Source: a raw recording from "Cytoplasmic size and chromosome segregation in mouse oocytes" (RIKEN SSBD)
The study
The authors artificially halve or double the cytoplasm of mouse oocytes, film them alongside controls during meiosis I, and test whether cytoplasmic size affects the acentrosomal spindle and the chromosomes.

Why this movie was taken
It is one of many recordings collected to compare oocytes of different cytoplasmic size. Whether this oocyte is halved, doubled or a control was not recorded, nor was its stage at the first frame. It was not selected for what it shows and may be uneventful. Left panel: confocal fluorescence, a maximum projection of 11 planes 4 µm apart, so depth is lost; green (EGFP) is probably spindle microtubules and magenta (mCherry) probably chromosomes, both inferred because the archive names no markers. Right panel: transmitted light, middle plane only. Each field is 53 µm wide (0.119 µm per original pixel), so parts of the cell may lie outside it. 200 frames, about 5.03 min apart, 0 to 1000 min; 10 are missing and black. Jumps of the whole field are probably the microscope re-centring. Images are smoothed, with fixed contrast per channel; bleaching is uncorrected.

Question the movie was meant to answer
How do the spindle and chromosomes behave over time in this oocyte, for comparison between cytoplasmic sizes?

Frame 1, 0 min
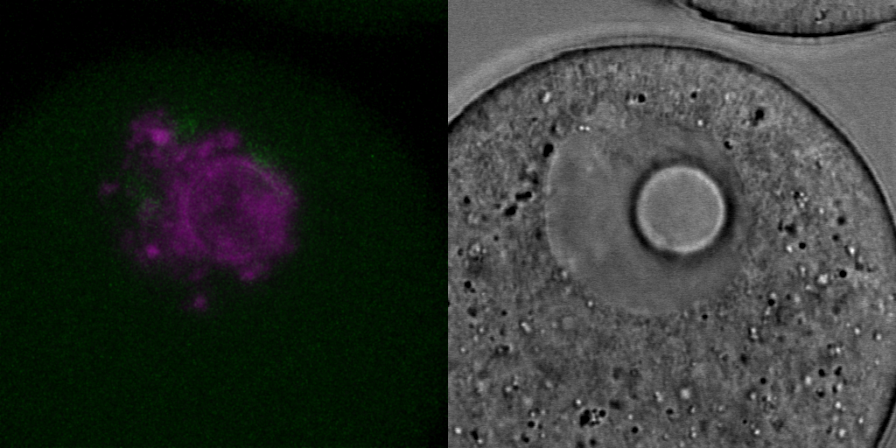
This is a mouse oocyte still in prophase I arrest, or just leaving it. The transmitted-light plane shows the nucleus, or germinal vesicle, as a smooth, organelle-free region roughly 23 µm across, holding one large round nucleolus. A germinal vesicle this clear suggests that breakdown has not happened, although its edge is sharp only on one side, so I cannot confirm that the envelope is complete. The nucleus looks fully grown but the cell looks small: its cortical arc fits a circle about 62 µm across, against 70–80 µm for mouse oocytes (PMC4728387). Its cytoplasm has probably been roughly halved, though a partial outline cannot prove it.

The probable chromosome marker forms a hazy rim around the nucleolus, with patches scattered through the rest of the nucleus. Chromatin is therefore gathered on the nucleolar surface but not yet packed into distinct bivalents. The probable microtubule marker is mostly diffuse in the cytoplasm, with a few patches near the nucleus that may be microtubule-organizing centres. No spindle exists.

In mouse oocytes generally, Cdk1 activation dissolves the envelope and condenses the chromosomes. Lacking centrioles, the oocyte then builds its spindle from many organizing centres and chromatin-driven microtubule growth, sorts them into two poles, aligns the bivalents, and moves the spindle to the cortex to expel a small polar body. The experiment asks whether the volume of cytoplasm, which supplies and dilutes these factors, changes spindle assembly and chromosome behaviour.

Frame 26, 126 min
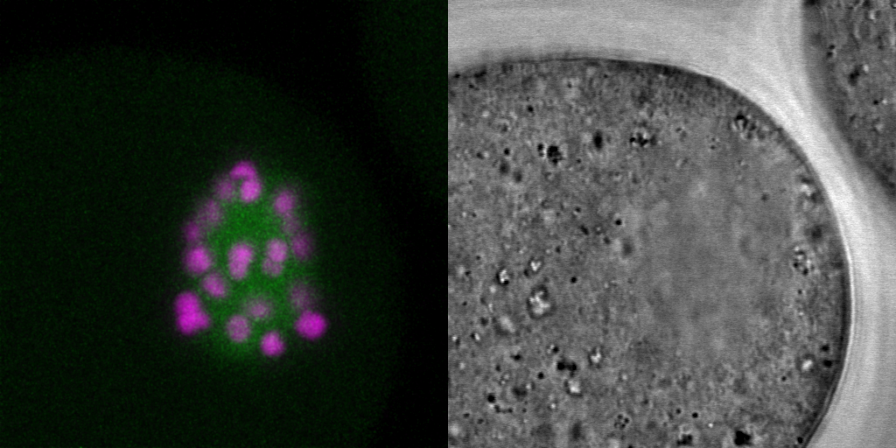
The oocyte has resumed meiosis I and built a microtubule mass that is elongating, but it has not yet aligned its chromosomes. The clear nucleus and nucleolus are lost from the transmitted-light plane by 20 min, so the first frame probably caught it just before germinal vesicle breakdown. Chromatin then forms condensing strands and a bright ring, probably around the nucleolar remnant. By 40 min it has compacted into clumps with microtubules among them, and by 60 min chromosomes surround a rounded microtubule ball.

Between 60 and about 106 min the chromosome-microtubule assembly lengthens from roughly 17 to 25 µm, then changes little. In mouse oocytes, kinesin-5 and related motors sort microtubules into two poles, which probably drives this elongation. Distinct bodies, probably bivalents, lie mostly around the mass and along its whole length, with no plate: this is prometaphase. Many probably ride its surface, though the projection hides depth. Organelles stay excluded from the spindle region.

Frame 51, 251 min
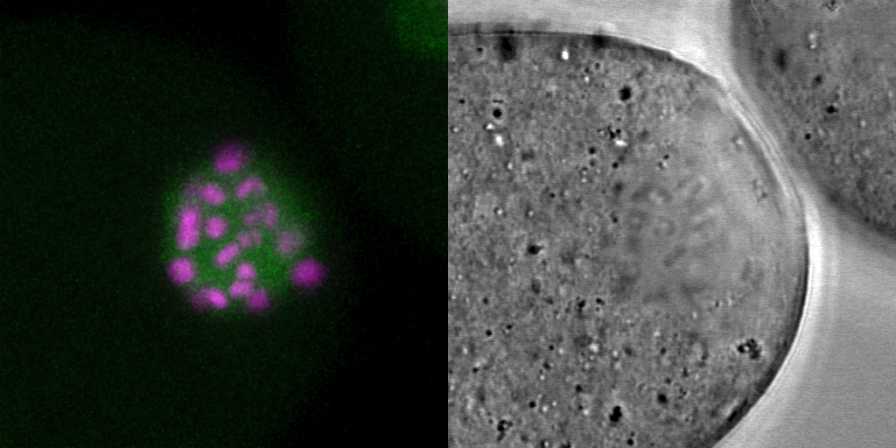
The oocyte is organising prometaphase, and its spindle has probably moved toward the cortex and tilted. From 126 to 191 min, chromosomes that had lined the whole length of the mass gather into a loose belt around its middle, leaving probable microtubules protruding on both sides and one chromosome behind near a pole. This suggests a bipolar spindle, with chromosomes carried toward its equator by kinesins and kinetochore attachments.

By 211 min the chromosomes again form an open, rounded array, now about 20 µm across. This is probably the belt seen closer to end-on: individual chromosomes also become visible together in the single transmitted-light plane. True loss of alignment remains possible, because the projection hides depth.

The organelle-free region now reaches the cortex beside the neighbouring oocyte, and the gap between outermost chromosomes and cell edge falls from roughly 9 to 4 µm. Actin-dependent migration could explain this, but so could rotation of the oocyte. Anaphase has not begun.

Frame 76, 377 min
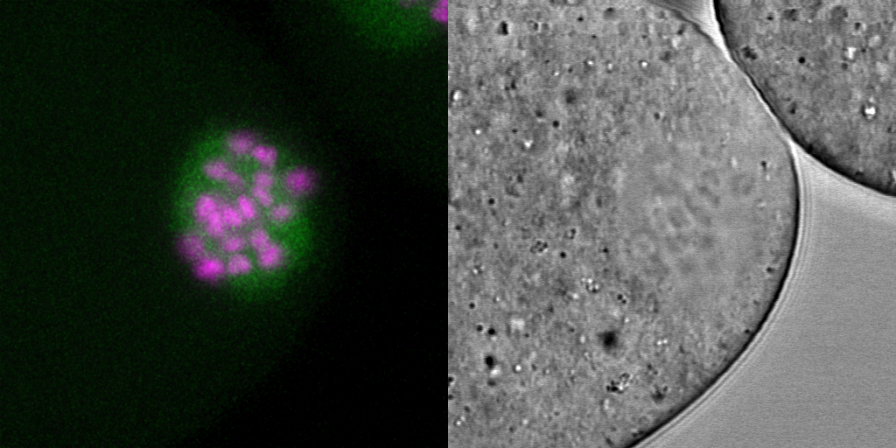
The oocyte stays in prometaphase or early metaphase of meiosis I, with a spindle beneath the cortex that appears to rock rather than divide. At 291 min probable microtubules protrude from opposite sides of a tilted chromosome band. By 337 to 357 min the chromosomes again form an open disc about 17 µm across, many visible together in the single transmitted-light plane, and at 377 min microtubules flank a broad diagonal band. These changing views support the earlier end-on interpretation over loss of alignment, although reorganisation within the spindle remains possible.

Roughly 20 bodies can be counted at 337 min, consistent with the mouse's 20 bivalents still being intact. A few stay at the edge, so alignment looks loose. The outermost chromosomes remain about 4 µm from the cortex, so migration has probably stalled or finished. Six hours after breakdown, mouse oocytes commonly still await anaphase, restrained by the spindle checkpoint and incomplete APC/C activation; neither is measured here.

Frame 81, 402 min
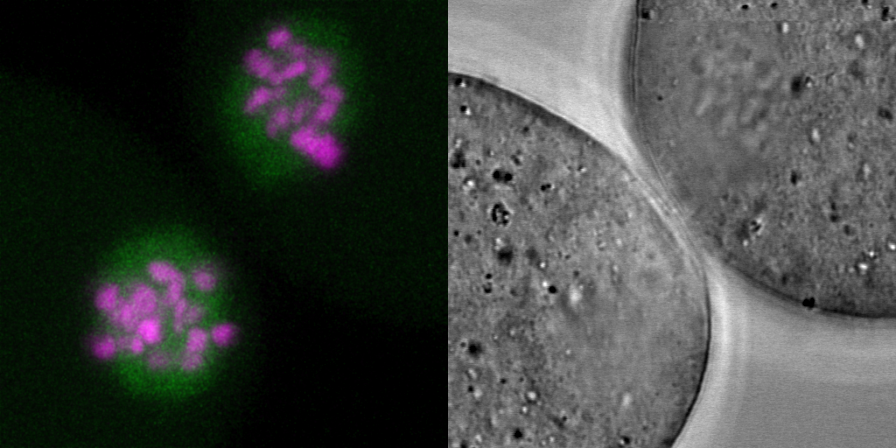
The oocyte remains in prometaphase or early metaphase of meiosis I. Its bivalents stay in one loose group, with no separating sets and no polar body. The spindle has probably tilted again: the array is an open disc about 19 µm long at 387 min, then by 402 min a broad band about 17 by 13 µm, with probable microtubules extending beyond it on two opposite sides. Fewer chromosomes now show in the single transmitted-light plane, as expected if the disc tipped out of it, although a focus shift could contribute. Tightening of the plate is possible too, but outlying bivalents persist, so alignment still looks incomplete.

The outermost chromosomes lie about 3 µm from the cortex, too small a change to show renewed migration.

The field shift brings in a neighbouring oocyte, also undivided, with an open chromosome ring in a spindle beneath its cortex and several chromosomes clustered at one edge. Delayed anaphase is therefore not peculiar to our oocyte, but the neighbour's cytoplasmic size is unknown.

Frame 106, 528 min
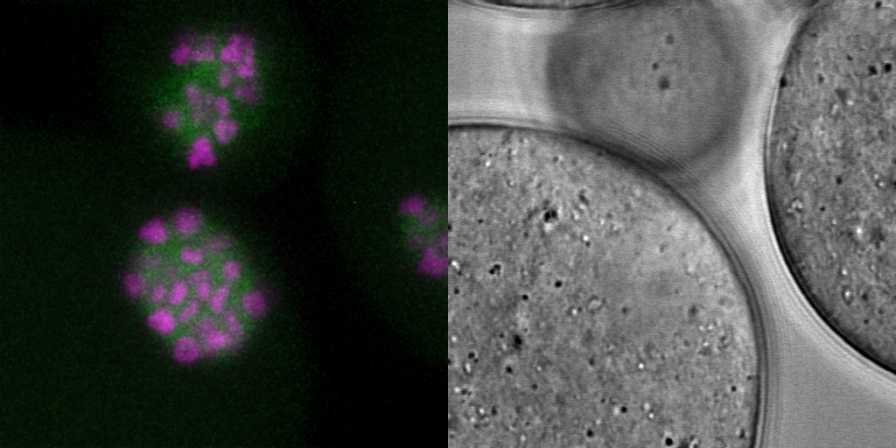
The neighbouring oocyte completes the first meiotic division, while ours forms its metaphase I plate. By 412 min the neighbour's chromosomes appear as smaller, more numerous bodies, probably early anaphase seen nearly end-on. By 417–422 min two sets lie about 12, then 16 µm apart, with microtubules between them, as one set enters a budding polar body. This fits separase cleaving cohesin after APC/C activation, though neither is visible here. By 442–462 min each set compacts and the midzone narrows to a midbody-like bridge. By 508 min both sets loosen into individual chromosomes. In mouse oocytes, Cdk1 reactivation then drives entry into meiosis II without a nucleus or DNA replication; the polar body's chromosomes, now spread among faint microtubules, probably share that state.

Over the same minutes our bivalents close up into a plate. The loose band of 402 min is about 15 by 9 µm at 412 min and 15 by 7 µm at 417 min, across a spindle roughly 22 µm long, and it stays this compact until about 490 min. The thinning probably combines congression with a more edge-on view. By 508–528 min the bivalents appear as a disc again, about 20 separate bodies, probably the plate tipped end-on. No separation is visible.

The neighbour's prompt anaphase weakens my earlier suggestion that both oocytes were delayed.

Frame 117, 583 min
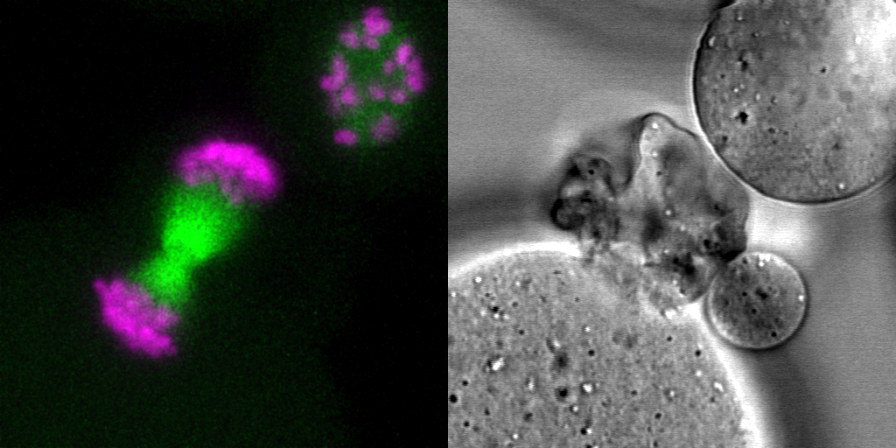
Our oocyte completes anaphase I chromosome segregation and is pinching off a polar body. At 538 min the bivalents still form one group, supporting metaphase rather than hidden anaphase at 528 min. By 543 min it has become a longer field of smaller, more numerous bodies, about 19 by 12 µm: homologues are probably already parting, seen obliquely. Two sets are clear by 548 min, about 11 µm apart, and they reach about 22 µm by 563 min, with little change afterward; tilt makes the early distances minimum estimates. No laggard is evident, though chromosomes cannot be counted reliably.

Probable microtubules brighten strongly between the sets, then narrow to a waist at the oocyte surface. Antiparallel bundling and sliding probably drove separation, while an actomyosin ring constricts the midzone. Whether abscission is complete is not visible.

The cortex is active from the start of anaphase. A rounded bulge appears beside the spindle by 548 min and persists as a small sphere without chromosome signal, probably a cytoplasmic bleb or fragment. From 558 min a separate, larger, lobed protrusion emerges and holds the outer chromosome set: probably the polar body, with an unstable, blebbing cortex.

The neighbour's probable polar body keeps its chromosomes condensed, in an open ring.

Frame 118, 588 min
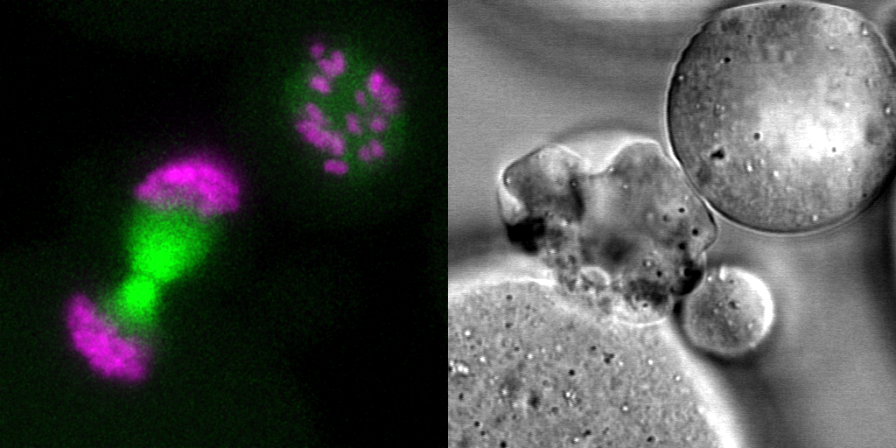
Our oocyte is in late cytokinesis of meiosis I: the furrow holds a narrowed central spindle, while the chromosome sets have stopped moving apart. They remain about 21 µm apart, and the microtubule bundle between them has a waist near 3.7 µm. That is almost unchanged from 3.8 µm five minutes ago, so the ring is closing slowly. A small bright lobe now stands out on the oocyte side of the waist, with a larger one on the polar-body side. Microtubule signal stays strong up to the constriction, which fits an actomyosin ring compacting overlapping midzone microtubules toward a midbody. The bridge is still continuous, so abscission has probably not happened.

The polar-body cortex reshapes much faster than the chromosomes move. In five minutes its shrunken side lobe swells into a smooth bulge and its tall peak subsides. This supports blebbing, probably cytoplasmic pressure acting where the contractile cortex is weak, though a focus change may contribute.

The adjacent sphere still lacks chromosome signal, and the neighbour's probable polar body keeps separate, condensed chromosomes.

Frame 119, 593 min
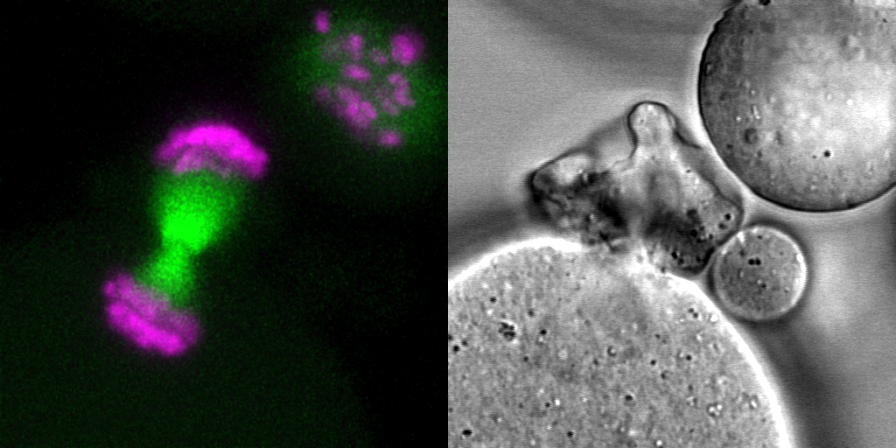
Our oocyte remains in late cytokinesis, with no sign that the bridge has been cut. The chromosome sets stay between 21 and 22 µm apart, and the microtubule bundle runs unbroken between them. Its waist, now near 3.3 µm, continues the slow closure. The compact bright lobe on the oocyte side is now a dimmer, longer band, while the polar-body side keeps its signal. Midzone microtubules may be starting to come apart on the oocyte side, but the bundle has also turned slightly, which could change its projected shape.

The polar body's cortex remains far more active than its spindle. Its two broad lobes are replaced by a finger about 5 µm wide above a flatter, angular body, while its chromosome set keeps its arc. Shifting cortical contraction probably squeezes cytoplasm outward at weak sites, although the single plane may also exaggerate the change.

The neighbour's probable polar body still holds separate, condensed chromosomes.

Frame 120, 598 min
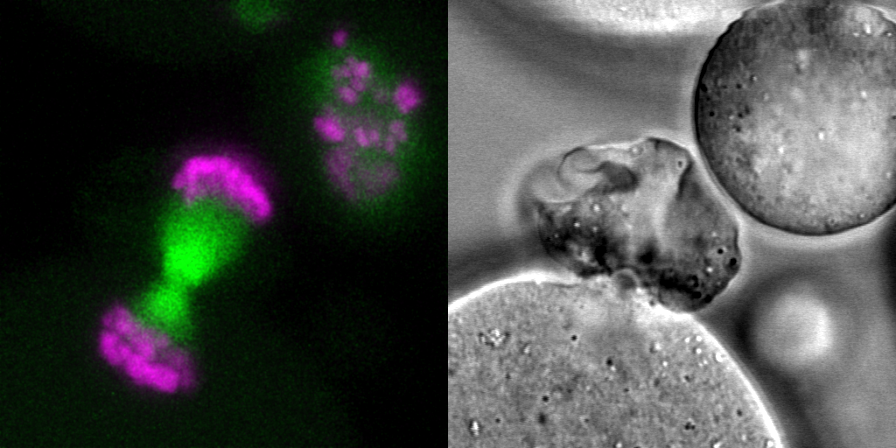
Our oocyte is still in late cytokinesis, its furrow tightly closed around an unbroken central spindle. The chromosome sets are between 22 and 23 µm apart, at most slightly wider than before. The microtubule bundle is a clear hourglass with a waist near 3 µm, so slow closure continues. The oocyte-side half dims further, now faster than the polar-body half, so the fading seen at 593 min persists. This supports loss of midzone microtubules beginning on the oocyte side, though tilt could still add to it. A round body about 3 µm across now lies at the waist in transmitted light, between oocyte and polar body. It could be the constricted bridge or a small furrow bleb, and abscission is not evident.

The polar body has lost its finger: its top is flatter and the shoulder beside it has filled out, with smooth, curled blebs on that side. Cortical contraction probably drives cytoplasm from one weak site to another. The small sphere is now out of focus, so a changed optical plane contributes.

The neighbour's probable polar-body chromosomes remain condensed and individually separate.

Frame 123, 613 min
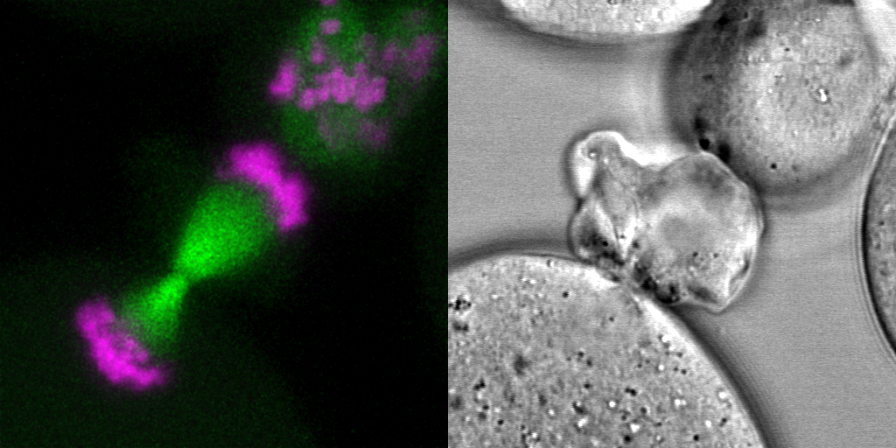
Our oocyte is still in late cytokinesis, and its central spindle may be elongating again. After holding near 21 to 22 µm since 563 min, the distance between chromosome sets rises steadily to about 27 µm. Antiparallel microtubule sliding could push the sets apart, but the bundle also rotates, and levelling of a tilted spindle would lengthen its projection too. The microtubules now form two cones meeting at a waist of roughly 2.4 µm, consistent with furrow compaction. They remain continuous, so abscission is not evident. The round body at the waist is gone by 603 min, making a transient furrow bleb or out-of-focus structure more likely than the bridge itself.

The polar body keeps remodelling: its main lobe becomes smoother, while an upright side lobe persists, bounded by a crease. Its granules crowd near the furrow, leaving a clear region where the spindle lies.

In the neighbour's probable polar body, condensed chromosomes now form a loose row with more microtubule signal on both sides. This may be a rudimentary meiosis II spindle, although entry into the imaged planes could explain the brightening.

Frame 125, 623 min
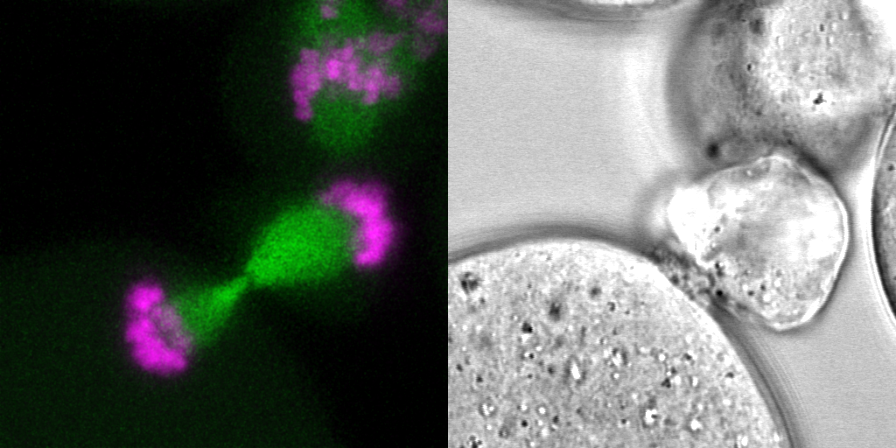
Our oocyte is still in late cytokinesis, with the furrow pressing its central spindle toward a midbody-like bridge. The waist narrows from about 2.4 to 1.7 µm, and the microtubule cone on the oocyte side becomes slimmer and dimmer while the polar-body cone stays broad. This continues the earlier dimming and suggests microtubules are disassembling first on the oocyte side, but tilt could contribute. Signal still spans the waist, so abscission is not evident.

The chromosome sets move only from about 27 to 28 µm apart while the bundle swings by roughly 20°, so the renewed elongation I proposed at 613 min has slowed or was mostly levelling. Both sets cup around the spindle ends and remain condensed.

The polar body loses its upright side lobe by 618 min and becomes rounder, suggesting its cortex is calming, although a bright, out-of-focus lobe persists beside the furrow.

The neighbour's polar-body chromosomes keep their loose row between two microtubule masses, strengthening the case for a rudimentary meiosis II spindle.

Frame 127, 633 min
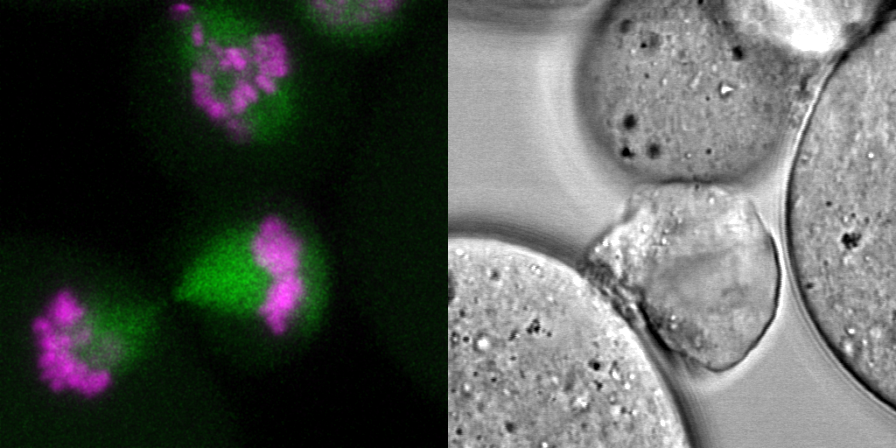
Our oocyte is finishing cytokinesis, and the microtubules of its anaphase spindle are being lost, mainly on the oocyte side. The waist is still a continuous thin strand at 628 min, but by 633 min the polar-body cone tapers to a point and little signal crosses the furrow. The oocyte-side cone fades to a broad haze beside its chromosomes. Loss of Cdk1 activity is known to let midzone bundles form at anaphase; their later disassembly here probably follows furrow closure. The dim gap could be a thin bridge or a dense midbody, so abscission remains unproven.

The chromosome sets stay about 27 µm apart, so elongation has stopped. The oocyte set shows more separate lumps, perhaps loosening toward meiosis II. In the polar body, faint signal now appears on the cortical side of the chromosomes: probably new microtubules, or diffuse cytoplasmic marker.

The polar body loses its furrow-side bulge and flattens against the neighbour's rounded polar body, whose chromosomes, turned into an open ring, remain condensed between two microtubule masses.

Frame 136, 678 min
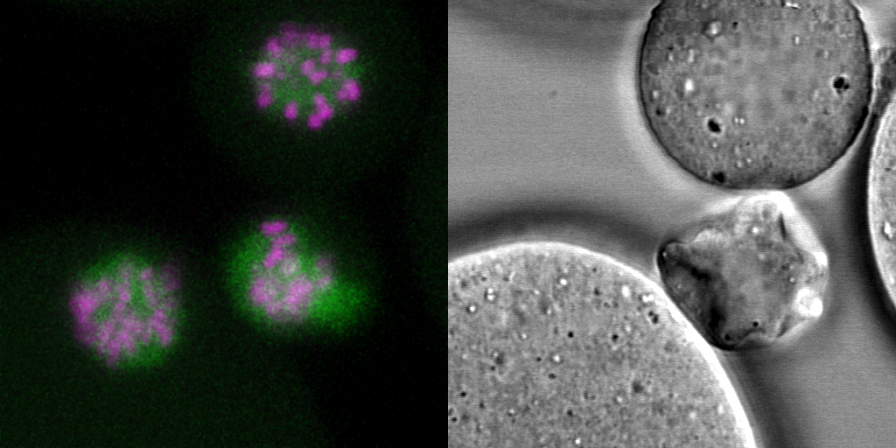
Our oocyte has left anaphase I and is building a meiosis II spindle without re-forming a nucleus. Its compact chromosome arc opens into a ring around new microtubules by 643 min. By 663 to 678 min, separate condensed chromosomes are scattered through a microtubule ball about 13 µm across, resembling prometaphase. Renewed Cdk1 activity probably keeps chromatin condensed while nucleation near it rebuilds the spindle.

The polar body follows in parallel: its furrow-facing cone shrinks as microtubules gather beyond the chromosomes, supporting new polymer over diffuse marker at 633 min. Its chromosomes then scatter, some forming a tail, with microtubules lopsided by 678 min.

As the midzone signal disappears, the sets come closer, from about 26 to 17 µm at 663 min, then 20 µm. Loss of the spacing bundle and polar-body rolling could both contribute; abscission remains unproven. The polar-body cortex becomes folded, with clear blebs outside the granular cytoplasm.

The neighbour's polar body gathers a stray chromosome into an open disc by 663 min, suggesting congression, though viewing angle changes too.

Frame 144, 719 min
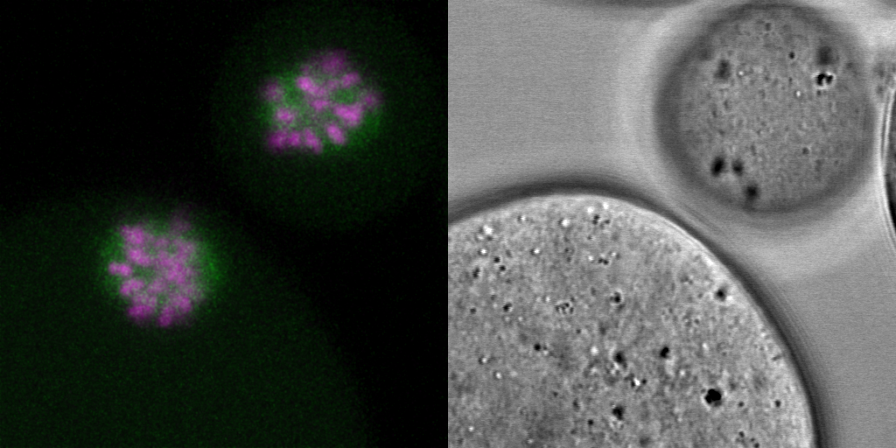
Our oocyte has probably separated from its polar body, while its meiosis II spindle keeps organising. From 683 to 698 min the polar body slides along the oocyte surface, taking the two chromosome sets from about 23 to 38 µm apart, and it then leaves the field. No stretched bridge or microtubule strand follows it, which supports completed abscission, although a thin unlabelled tether or rotation of the oocyte cannot be excluded. Its folded outline looks rounder by 693 min, partly because focus changes. Its chromosomes remain condensed, with an outlying group at 698 min.

The oocyte's scattered chromosomes resolve into a rosette by 693 min, then form a slightly smaller group, about 11 by 13 µm, with probable microtubules bordering it by 719 min. This fits prometaphase II congression, perhaps seen near end-on. No bipolar plate is clear.

The neighbour's probable polar body briefly shows one outlying chromosome, then a tilted array, without anaphase. Changing orientation may explain this.

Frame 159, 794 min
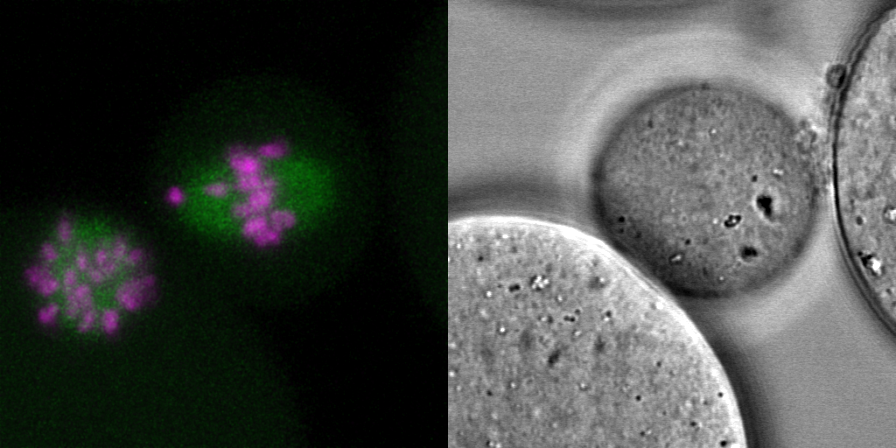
Our oocyte has probably formed a bipolar meiosis II spindle, with its chromosomes at or near the equator. At 734 min they narrow to a tilted band flanked by probable microtubules, then open again into a rosette, supporting my earlier end-on reading. The rosette reaches about 15 by 12 µm, wider than at 719 min, so the plate may be loosening or simply facing us more squarely. No anaphase occurs; mouse eggs normally arrest at metaphase II, held by Emi2 inhibition of APC/C.

The neighbour's probable polar body builds a clear spindle, about 18 µm long at 794 min, so "rudimentary" undersold it. It is already bipolar at 729 min. Most chromosomes gather in an irregular plate, but one or two stay near a pole from about 729–739 min, and one now lies just beyond it, about 9 µm from the plate. Failed congression or attachment is likelier than anaphase.

This body presses against our oocyte by 744 min, flattening its cortex without visibly disturbing its spindle. At about 26 µm across, it is unusually large for a mouse polar body.

